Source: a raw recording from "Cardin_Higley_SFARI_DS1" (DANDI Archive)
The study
MeCP2 regulates gene expression; its loss causes Rett syndrome and its excess causes MECP2 duplication syndrome. The authors used widefield calcium imaging of the neocortex in awake, head-fixed mice to compare large-scale activity in control, MeCP2 knock-down and MeCP2 overexpression animals.

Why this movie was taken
It is one of many recordings in that comparison, not chosen for what it shows. Female mouse 20026, CRISPR MeCP2 knock-down; dorsal neocortex, both hemispheres from above. GCaMP brightens with pooled neural activity; each pixel pools many cells; blood-flow effects were corrected by the authors. Left: fluorescence, fixed contrast. Right: dF/F against each pixel's clip mean, -3.5% (black) to +4.7% (white), smoothed, dim and noisy pixels damped. Midline and rear-vein changes are likely residual blood signal; mottling is noise. Clip 0 to 59.7 s, 200 frames, about 0.3 s apart, each averaging 3 raw frames (10 Hz); every 4th line used, then interpolated, so fine detail and fast events are blurred. No motion or bleaching correction by the clip's makers. Scale not recorded; view may be rotated or mirrored. The session included air puffs at unknown times. Wheel speed (2 s means): running from about 6 to 20 s, peak 12 cm/s, otherwise 0.

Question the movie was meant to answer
How does large-scale cortical activity vary over space and time in this animal, and does it relate to running?

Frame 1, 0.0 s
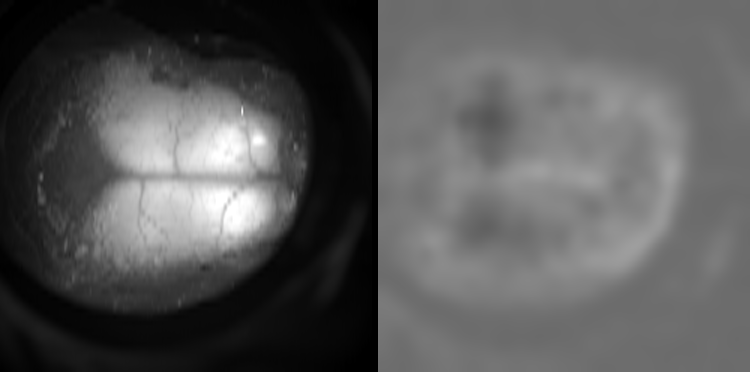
The system is the dorsal neocortex of an awake, head-fixed mouse, with both hemispheres lying either side of the midline sinus. The hemispheres splay apart at the rear, so visual areas should lie near that end and motor areas toward the opposite, frontal end, with somatosensory cortex between. Excitatory and inhibitory neurons in these areas are linked by long-range cortical connections, by the callosum across the midline and by the thalamus. In other mice, arousal and locomotion shift this network through neuromodulators such as acetylcholine and noradrenaline. MeCP2 tunes neuronal gene expression, so its knock-down could alter this coordination, though one animal without a control cannot show that. The recording can ask how pooled GCaMP activity changes around the coming run.

Now the mouse is still, and most of its cortex is slightly above its clip average, by roughly 1%. Posterior cortex is the exception: a patch in each hemisphere sits modestly below its own mean, roughly mirrored across the midline, which suggests a shared lull, perhaps in visual and neighbouring areas. The brighter midline and frontal rim are more likely blood or edge signal than neural activity. Strong raw fluorescence in frontal cortex may reflect indicator expression or illumination, so it does not by itself mean those neurons are more active.

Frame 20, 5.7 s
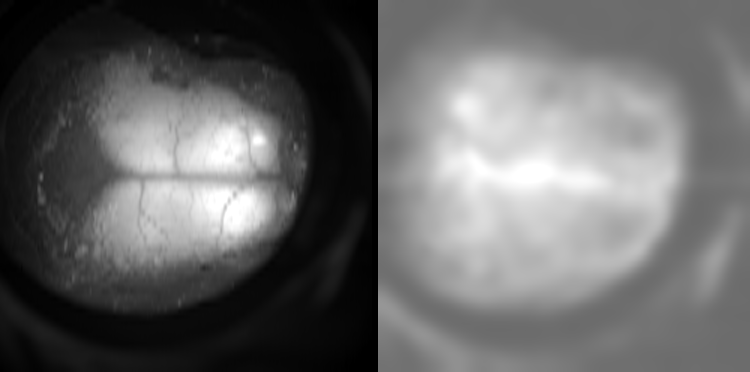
The dorsal cortex switches from quiet fluctuation to a nearly global, bilateral rise just as the mouse is about to run. The posterior lull noted earlier was not confined to visual areas: by 0.9 to 1.8 s it spreads across much of both hemispheres. A mild rise follows at 2.4 to 3.3 s, clearest in frontal cortex, and activity is back near its mean by 4.2 s. The main rise begins by 5.4 s and averages about 3% by 5.7 s, strongest in posterior and medial cortex and weaker, near 2%, in a frontal patch on each side.

The wheel still averages 0 from 4 to 6 s, so this rise comes before sustained running, although the 2 s means could hide a first step. That order fits an arousal or preparatory signal: in other mice, cholinergic and noradrenergic axons across the dorsal cortex also become active before walking starts (PMC10238096). Whisking, or an air puff that triggered both, remain possible. Reflections outside the cortex brighten in step, as scattered cortical fluorescence would, so they do not by themselves point to movement. The still brighter midline probably carries blood signal.

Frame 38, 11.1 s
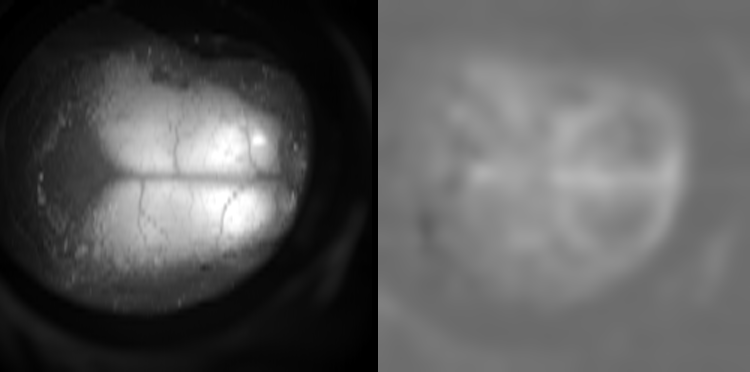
Dorsal cortex turns the broad onset rise into a patterned, fluctuating response, which then subsides as the mouse slows. From 6.6 s, a patch in each hemisphere just behind the weak frontal zone stands out, roughly mirrored across the midline and peaking above 4% at 6.9 s. By position these are probably limb somatosensory and adjoining motor areas, driven by stepping feedback and motor commands and coordinated by the callosum or shared thalamic input; voltage imaging in other mice finds limb motor cortex depolarized throughout running (PMC5883328). After a dip at 7.8 to 8.4 s, activity jumps at 8.7 s and stays high to 9.6 s across posterior, medial and sensorimotor cortex, a little stronger in one hemisphere. It then falls, but at 11.1 s most areas are still 1 to 2% above their means.

The wheel slows from 12 to 7 to 3 cm/s over the same six seconds, so waning speed or arousal could explain the decline. The 8.7 s surge has no matching acceleration in the 2 s averages, so a change of effort, whisking or an unmarked air puff may have triggered it. The frontal patches stay lower throughout, perhaps from weaker recruitment, though their high baseline fluorescence could shrink dF/F. The rear-vein edge flickers, probably with blood signal.

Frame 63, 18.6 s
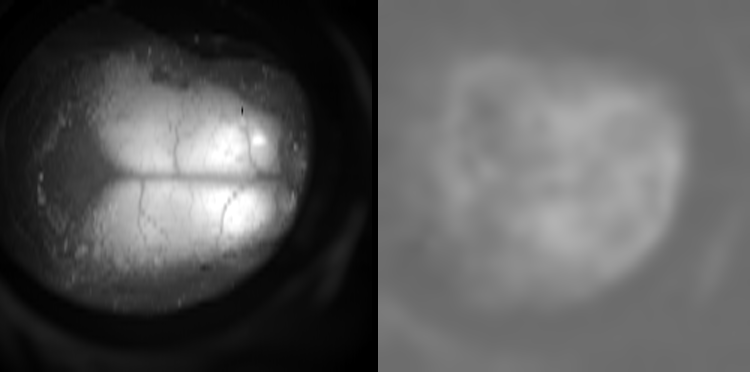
The dorsal cortex keeps switching between local and widespread activity while the mouse runs. At 12.3 s, one hemisphere's probable limb sensorimotor area becomes strongly active, near 3%, its mirror partner less so, while frontal cortex sits near its mean. Uneven stepping, a posture change or an unmarked air puff could drive such a lopsided response. By 13.5 s the two sides are even, as callosal or shared thalamic input could produce.

Both hemispheres surge from 14.7 to 15.3 s, most strongly in paired posterior patches, probably visual areas, where running onset depolarizes V1 in other mice (PMC5883328). The discrete patches favour neural recruitment. The surge then fades to within about 0.5% of the mean at 17.1 s, although the wheel averages 10 cm/s from 16 to 18 s, faster than during the surge. Pooled activity therefore comes in bouts rather than tracking speed steadily; adaptation or falling arousal could quiet neurons during steady running.

A weaker rise at 18.0 s spreads over both hemispheres and includes frontal cortex. By 18.6 s it has faded most in posterior areas, while frontal and sensorimotor cortex stay raised. High baseline fluorescence alone therefore does not explain the earlier frontal weakness; frontal recruitment itself probably varies.

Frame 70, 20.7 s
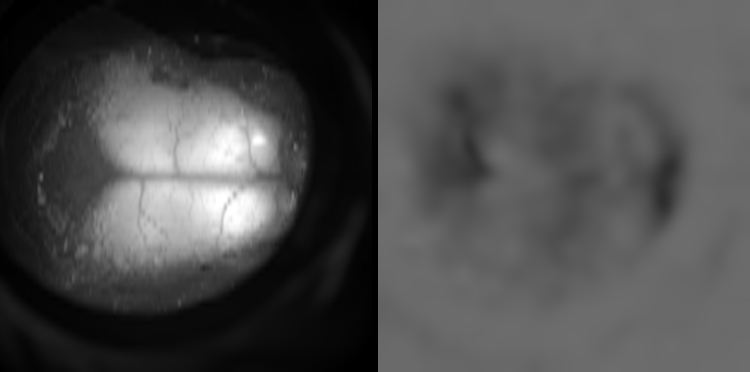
The dorsal cortex drops out of its running state as the wheel stops near 20 s, ending below its mean within about a second. Before that, at 18.9 s activity narrows to paired probable limb sensorimotor patches while posterior cortex weakens, then at 19.2 s it spreads back over both hemispheres, including posterior areas.

The decline is staggered. By 19.8 to 20.1 s most areas approach their means while lateral frontal cortex stays slightly raised on both sides, reversing its earlier weakness; motor commands for stopping or a posture change could sustain it. Sensorimotor areas then fall below their means by 20.4 s, and one posterior hemisphere follows more deeply. Loss of stepping feedback and waning arousal drive probably contribute, but the 2 s wheel averages cannot show which came first.

The darkest signals, at the frontal midline and rim and rear vein, probably reflect blood or movement; delayed vessel dilation could also deepen the cortical fall.

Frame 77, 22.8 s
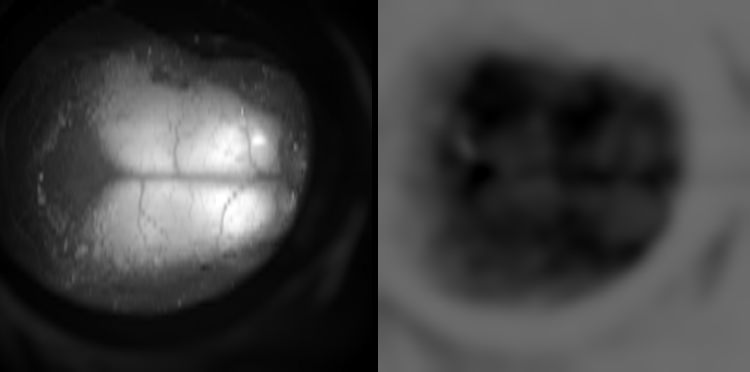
The dorsal cortex does not settle into a steady resting level after the run; it swings through a shallow lull, a partial recovery and then a much deeper, nearly global lull while the mouse is still. Both hemispheres sink modestly by 21.0 to 21.3 s, and frontal cortex recovers first at 21.6 s. At 21.9 s frontal areas are back at their means and sensorimotor areas are about 0.7% below, while posterior cortex stays at least 1% below on both sides, lowest in one hemisphere. The recovery is already fading at 22.2 s. Both sides then fall steeply within 0.6 s to 2 to 3% below their means, most deeply in that posterior area and the probable limb sensorimotor cortex of the same hemisphere, less in frontal cortex.

Such a shared fall probably reflects synchronized withdrawal of firing, through falling arousal drive or a thalamocortical slow fluctuation, with callosal links helping to align the sides. Delayed vessel dilation may deepen it, but the rebound and rapid second fall fit slow blood flow poorly as the sole cause. Reflections outside the cortex dim in step, as scattered cortical light would; a small change in illumination is not excluded, but the regional differences are better evidence of neural change.

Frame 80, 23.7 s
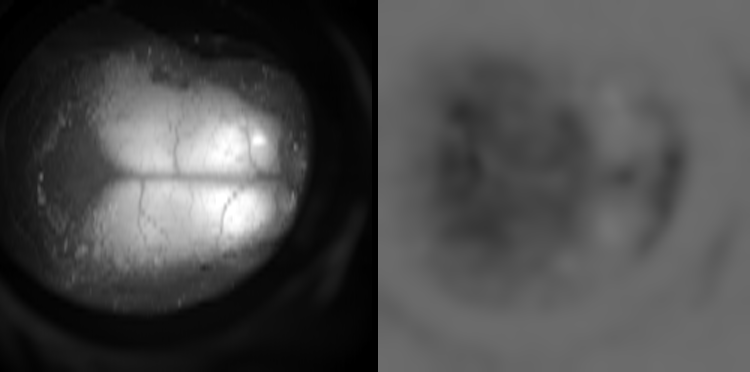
The dorsal cortex lifts partly out of its deep lull within about a second, and frontal cortex leads the recovery. At 23.1 s both hemispheres reach their lowest, about 3% below their means in posterior, medial and sensorimotor areas and nearer 2.3% in frontal cortex. By 23.4 s a frontal patch stands out on each side, and by 23.7 s both patches are at or slightly above their means while sensorimotor and posterior areas remain about 1% below.

The mouse is not running, so locomotion does not explain this rebound. A brief thalamocortical down-phase giving way to renewed firing is plausible, as are a small arousal shift, whisking or an unmarked air puff. Callosal or shared thalamic input probably aligns the two sides. Frontal cortex also led at 21.6 s, suggesting its excitability recovers sooner, but it fell less and so had less to regain. The swift, regionally staged rise supports a neural contribution over slow blood flow alone; the dark frontal rim and midline probably remain vascular signal.

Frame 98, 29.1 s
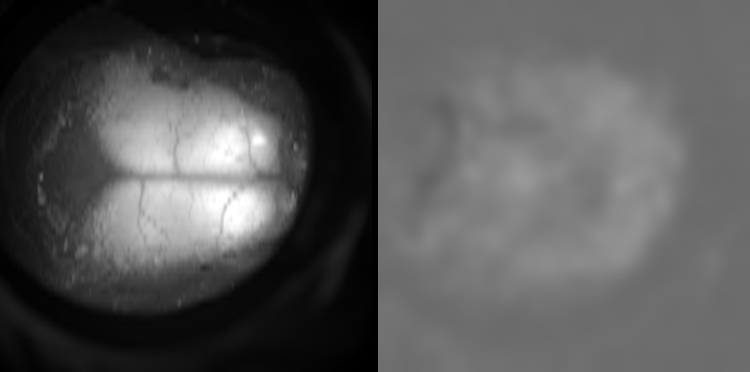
The resting dorsal cortex keeps cycling between shared lulls and rebounds. By 24.6 s sensorimotor and posterior areas have sunk again to about 2% below their means on both sides while the paired frontal patches are relatively spared. By 25.2 s frontal cortex has joined on both sides, leaving only a small spared patch in one by 25.5 s, and a posterior medial area, probably retrosplenial cortex, is less depressed.

Both hemispheres rebound abruptly by 26.1 s: frontal areas rise above their means, most clearly laterally, while posterior cortex only regains its own. They slip into another lull by 27.6 to 27.9 s, then rise broadly by 29.1 s, now including posterior medial cortex. With the wheel still, these seconds-long, irregular swings probably reflect fluctuating arousal and thalamocortical excitability; whisking, posture changes or air puffs could contribute. The changing regional pattern argues against light alone, and residual blood signal may add to the slower component.

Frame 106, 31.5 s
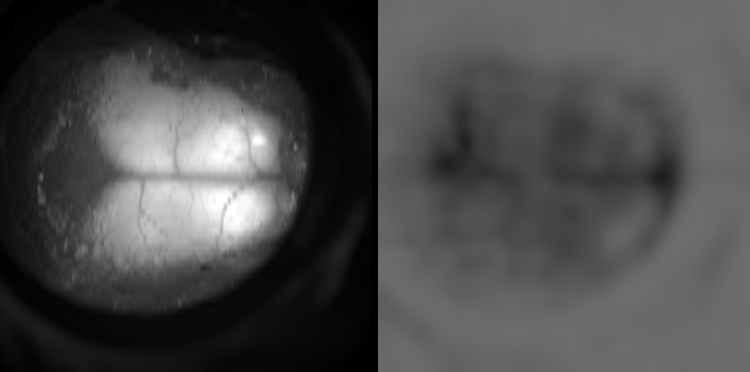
The dorsal cortex turns its broad rebound into another shared lull, again with frontal cortex the last to let go. Both hemispheres stay modestly above their means at 29.4 s, then medial and sensorimotor areas slip back by 30.0 to 30.3 s while lateral frontal cortex remains slightly raised on each side. The steepest fall comes between 30.6 and 31.2 s, when sensorimotor and posterior areas drop well below their means on both sides. By 31.5 s one frontal side has partly joined the lull while a patch in the other is still relatively spared.

The mouse is not running, so waning arousal or thalamocortical drive is a plausible cause, with frontal neurons perhaps sustained by recurrent input or small facial movements. This fall is more gradual than the one at 22.8 s, leaving more room for blood. The midline and rear vein go from bright at 30.0 s to very dark, as delayed vessel dilation after the rebound could produce, so vessels probably deepen the neural decline.

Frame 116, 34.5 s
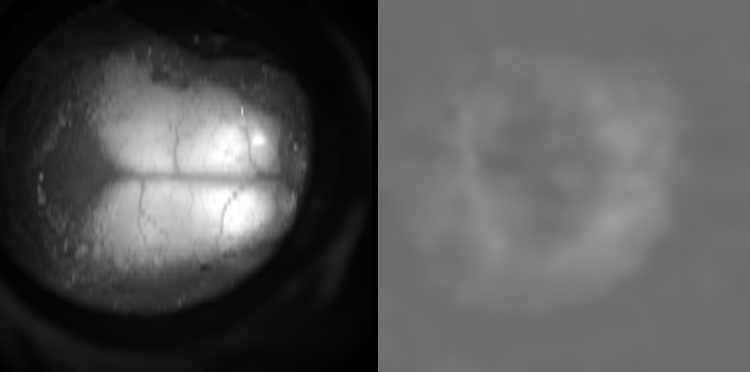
The dorsal cortex plunges into a nearly global lull that now takes frontal cortex with it, then rebounds from the front. By 32.1 s both hemispheres are 2 to 3% below their means, with frontal and sensorimotor areas as depressed as posterior cortex or more so. Frontal sparing is therefore a tendency of the earlier lulls, not a fixed property. At 32.4 s posterior areas deepen while frontal cortex eases slightly.

Recovery takes about two seconds, with most of it between 32.7 and 33.6 s, led by paired medial frontal patches, which reach their means first while lateral frontal cortex lags. By 34.5 s frontal, lateral and posterior margins sit slightly above their means, and central sensorimotor and medial areas are near theirs.

The wheel is still, so a shared pause in thalamocortical firing, ended by recurrent frontal excitation or a small arousal shift, is plausible. Reflections outside the cortex dim with the trough in proportion, as scattered cortical light would, and the front-first recovery supports neural change. The rear vein stays darkest until 33.0 s, and is still darker than neighbouring cortex at 33.6 s, as slower residual blood signal would.

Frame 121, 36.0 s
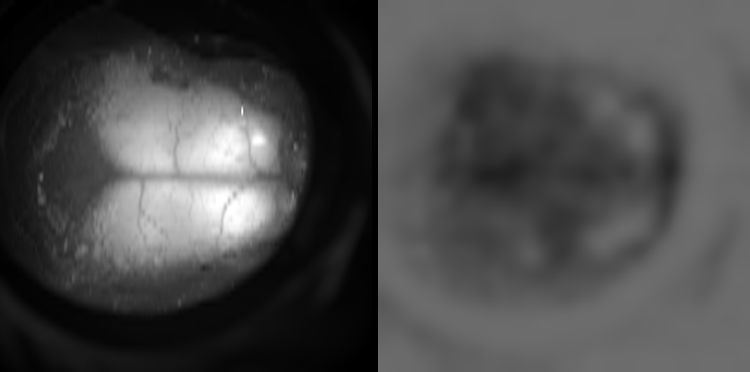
The dorsal cortex slides into another shared lull while its frontal areas hold on, returning to the frontal-sparing pattern that the 32.1 s trough had broken. Both hemispheres stay slightly raised at 34.8 s. Activity then drops first in posterior medial cortex, probably retrosplenial, at 35.1 s, spreads through sensorimotor areas by 35.4 s and takes in lateral posterior cortex by 36.0 s, more deeply in one hemisphere. Paired frontal patches stay above their means at 35.1 s and near them through 35.7 s. By 36.0 s frontal cortex is only about 0.6% low, against 1 to 2% elsewhere.

With the wheel still, this probably reflects waning arousal or thalamocortical drive that releases posterior and sensorimotor neurons first. Recurrent frontal excitation, or small licking or facial movements, could sustain the frontal pair, and callosal or shared thalamic input could keep it mirrored. The sustained frontal activity argues against a uniform loss of light. Blood may add to the medial fall, but cortex beside the midline drops at least as early and as far as the sinus itself, so its lead is probably not only vascular.

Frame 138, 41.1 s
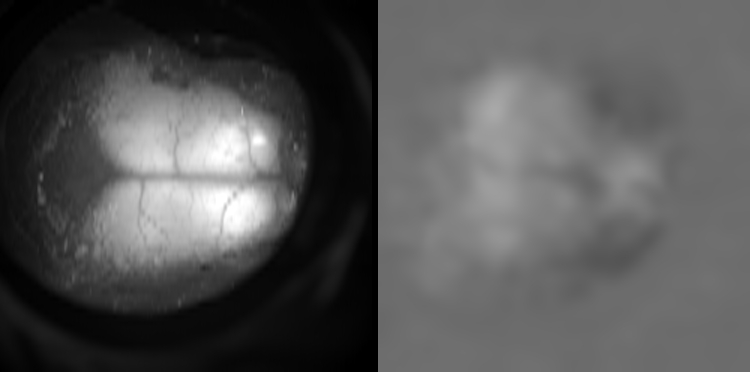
The dorsal cortex swaps which regions are suppressed: lateral frontal areas, which had been holding on, now fall out of step with the rest. The lull bottoms out at 36.6 s with frontal cortex partly included, and by 36.9 s the frontal areas re-emerge while posterior, medial and sensorimotor cortex are still deeply depressed. By 37.8 s the lateral frontal pair is the most depressed cortex, about 2.5% below its mean on both sides, while posterior medial areas have partly recovered and medial frontal cortex is less affected. The pair climbs most of the way back by 39.3 s, when medial frontal cortex is at its mean, then plunges again by 40.2 s. It is still low at 41.1 s as posterior, sensorimotor and midline frontal areas rise above their means.

Medial and lateral frontal cortex therefore behave separately. The posterior and medial weighting of the closing rise resembles the run-onset response, yet the wheel is still; an arousal shift, whisking or an air puff could recruit posterior cortex. Lateral frontal neurons may lose drive as licking or facial movement stops, or be inhibited. The pair lies near the edge of the bright cortex, so edge or blood signal could contribute, but the mirrored reversals within a second favour neural change.

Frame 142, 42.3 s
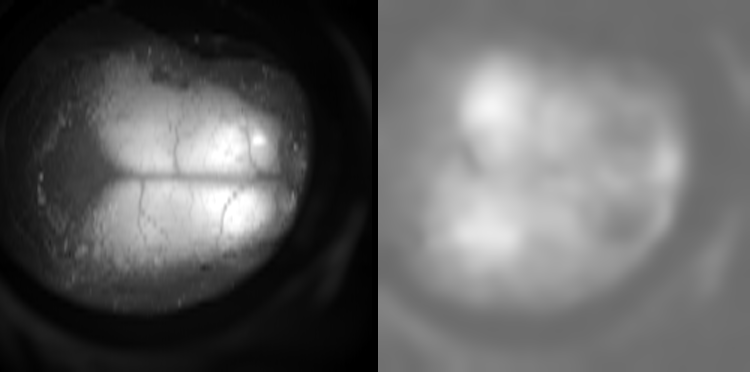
The still mouse's dorsal cortex escalates its posterior-led rise into a strong, bilateral surge, resembling the bouts seen during running. From 41.4 to 41.7 s most areas stay modestly above their means while lateral frontal cortex climbs out of its depression. Activity then builds by 42.0 s, led by one hemisphere, and jumps by 42.3 s, most strongly in paired posterior patches, probably visual and neighbouring areas. These patches reach about 4%, matching the running surges, but sensorimotor cortex reaches only about 2.3%, so the whole-cortex rise is smaller than the largest during the run. Locomotion is therefore not required for the posterior pattern; an arousal shift, whisking or an air puff could recruit posterior cortex through neuromodulatory and thalamic drive, with callosal links helping to pair the sides.

A smaller frontal patch in each hemisphere lags, now nearer the midline than the earlier depressed zone. These patches overlap the brightest baseline fluorescence, so reduced dF/F could contribute alongside weaker recruitment. Reflections outside the cortex brighten in proportion, as scattered cortical light would, and the posterior peaks support neural activation.

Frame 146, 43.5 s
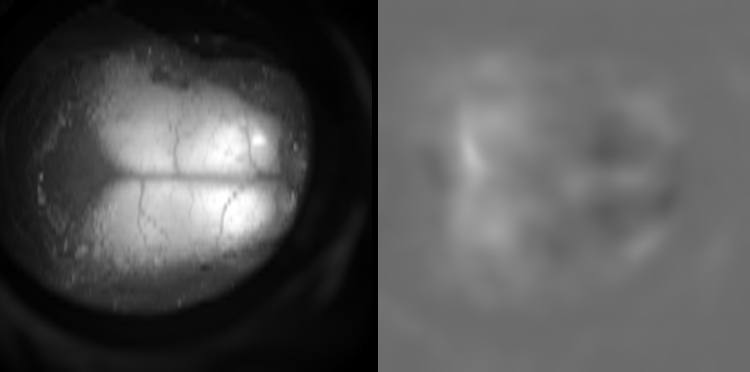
The dorsal cortex passes its surge from paired lateral posterior areas toward the midline, then lets it collapse to near baseline in about a second. By 42.6 s the two patches have merged into a posterior band spanning both hemispheres, probably as medial visual and retrosplenial neurons join through local and callosal connections or shared thalamic drive. Sensorimotor cortex fades first, while the posterior band persists to 43.2 s. Most of the remaining rise is lost by 43.5 s, plausibly as firing stops and GCaMP releases its calcium.

The paired frontal patches end slightly below their means. High baseline fluorescence could shrink a rise but not reverse its sign, so weaker drive or local inhibition probably contributes.

The rear-vein edge brightens to about 4% by 42.9 s and outlasts the cortex, so part of the medial peak is probably vascular signal. Cortex on both sides of the midline reaches about 3% as well, so the band is not vessel alone.

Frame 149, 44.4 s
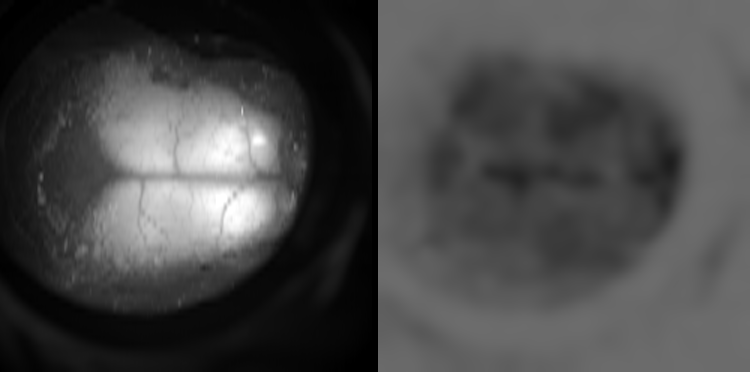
The dorsal cortex overshoots its mean after the surge and enters another shared lull, this time with frontal areas leading and posterior cortex holding on longest. At 43.8 s posterior areas are near or barely above their means while frontal cortex is already low, by about 0.7%. By 44.1 s the depression covers both hemispheres, about 1% in posterior and 1.4% in frontal and sensorimotor cortex. By 44.4 s the areas are nearly level, with one hemisphere slightly lower in its lateral frontal and lateral posterior areas. A small rear patch that lags at 44.1 s lies along the rear vein and is probably residual blood signal.

This reverses the frontal-last order at 31.5 and 36.0 s, so no region consistently leads these lulls. Adaptation, inhibition recruited by the surge or waning thalamocortical drive could quiet the neurons, with GCaMP decay smoothing the fall. The staggered order argues against a uniform loss of light. However, vessels dilating one to two seconds after the surge would also darken cortex, and the very dark midline and frontal rim suggest blood contributes.

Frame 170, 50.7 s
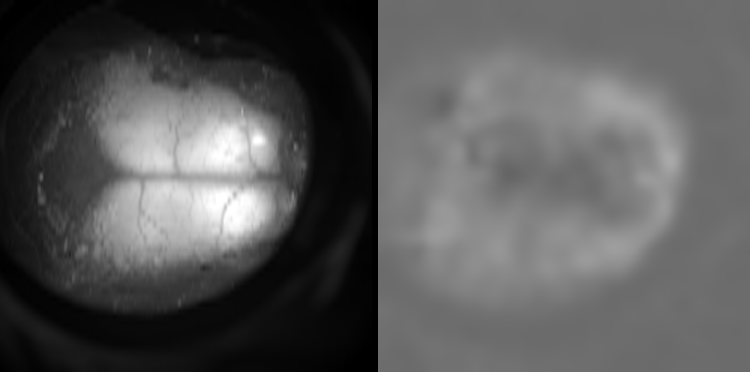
The still mouse's dorsal cortex deepens its post-surge lull into one of the strongest in the clip, recovers from the front, then lapses and rebounds again. By 45.6 s posterior, sensorimotor and medial areas are about 3% below their means on both sides, while medial frontal cortex is relatively spared. Activity eases briefly at 45.9 s, sinks again at 46.2 to 46.5 s, and then rises steeply between 46.8 and 47.1 s. By 47.4 s frontal cortex is at its mean, slightly above it on one side, and posterior medial cortex lags.

Two closely spaced, shared pauses in thalamocortical firing, ended by recurrent frontal excitation or an arousal shift, could explain this. The midline and the cortex beside it are deepest in the second dip, so slow blood signal may add to the medial trough.

Activity sags again around 49.2 to 49.8 s, most in medial cortex, then rises broadly by 50.7 s. Lateral frontal cortex now exceeds medial frontal, again separating these zones. This last rise is strongest near the cortical edge, so blood or edge signal may contribute.

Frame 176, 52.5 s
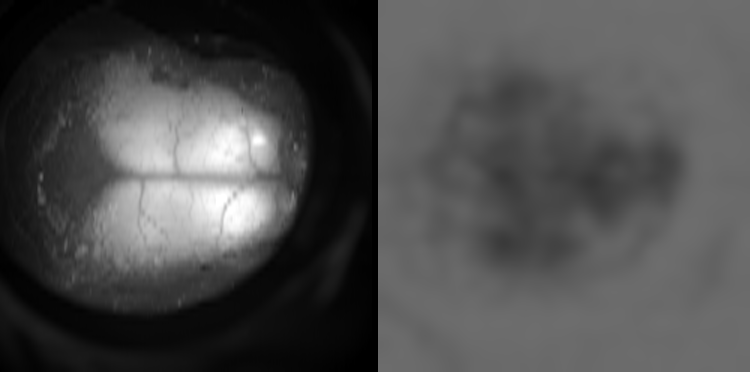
The dorsal cortex lets its brief rebound go from the middle outward, and the paired lateral frontal areas hold on longest. The rise peaks near 51.0 s. Central sensorimotor and medial frontal areas are back near their means by 51.3 to 51.6 s, and by 51.9 s much of the interior is slightly low while a lateral frontal patch in each hemisphere stays raised. These patches fade through 52.2 s to near their means by 52.5 s, as medial frontal and paired lateral posterior areas sink into another shared lull.

With the wheel still, waning arousal or thalamocortical drive could release most neurons first, while recurrent excitation, licking or facial movement sustains the lateral frontal pair. At 50.7 s edge signal was a concern, but the pair outlasts the frontal rim, which is already dark at 52.2 s, so it is probably partly neural. The rear-vein junction also outlasts the interior, still raised at 51.6 s, which probably reflects residual blood signal.

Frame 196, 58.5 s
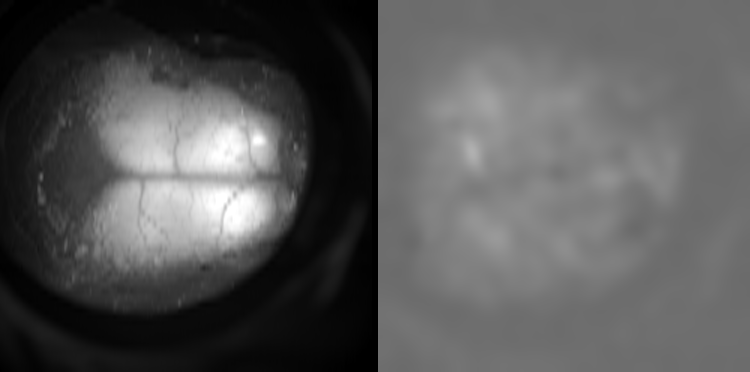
The still mouse's dorsal cortex sinks into one of the clip's deepest shared lulls, recovers, then sags again with its lateral frontal areas leading, and rises from the back. By 53.4 s both hemispheres are more than 2% below their means, with small medial frontal patches less depressed. The trough comes at 54.0 s, when sensorimotor and lateral frontal areas are nearly 3% down; it is easing at 54.6 s and nearly gone by 55.5 s. A prolonged drop in thalamocortical or arousal drive could quiet both sides together, and the very dark midline suggests that blood deepens it.

Activity sags mildly in medial cortex at 56.4 s, then more broadly by 56.7 s. At 57.0 s the paired lateral frontal areas fall to about 2.4% below their means, with sensorimotor cortex following less deeply, while posterior cortex is already recovering. By 58.5 s most cortex is above its mean, most clearly in both posterior areas, while lateral frontal cortex lags. This repeats the order seen between 40.2 and 41.1 s, so lateral frontal suppression before a posterior rise recurs in this animal. An arousal shift, whisking or an air puff could recruit posterior cortex. Large bilateral swings therefore continue without running, which modulates this network but is not its only driver.

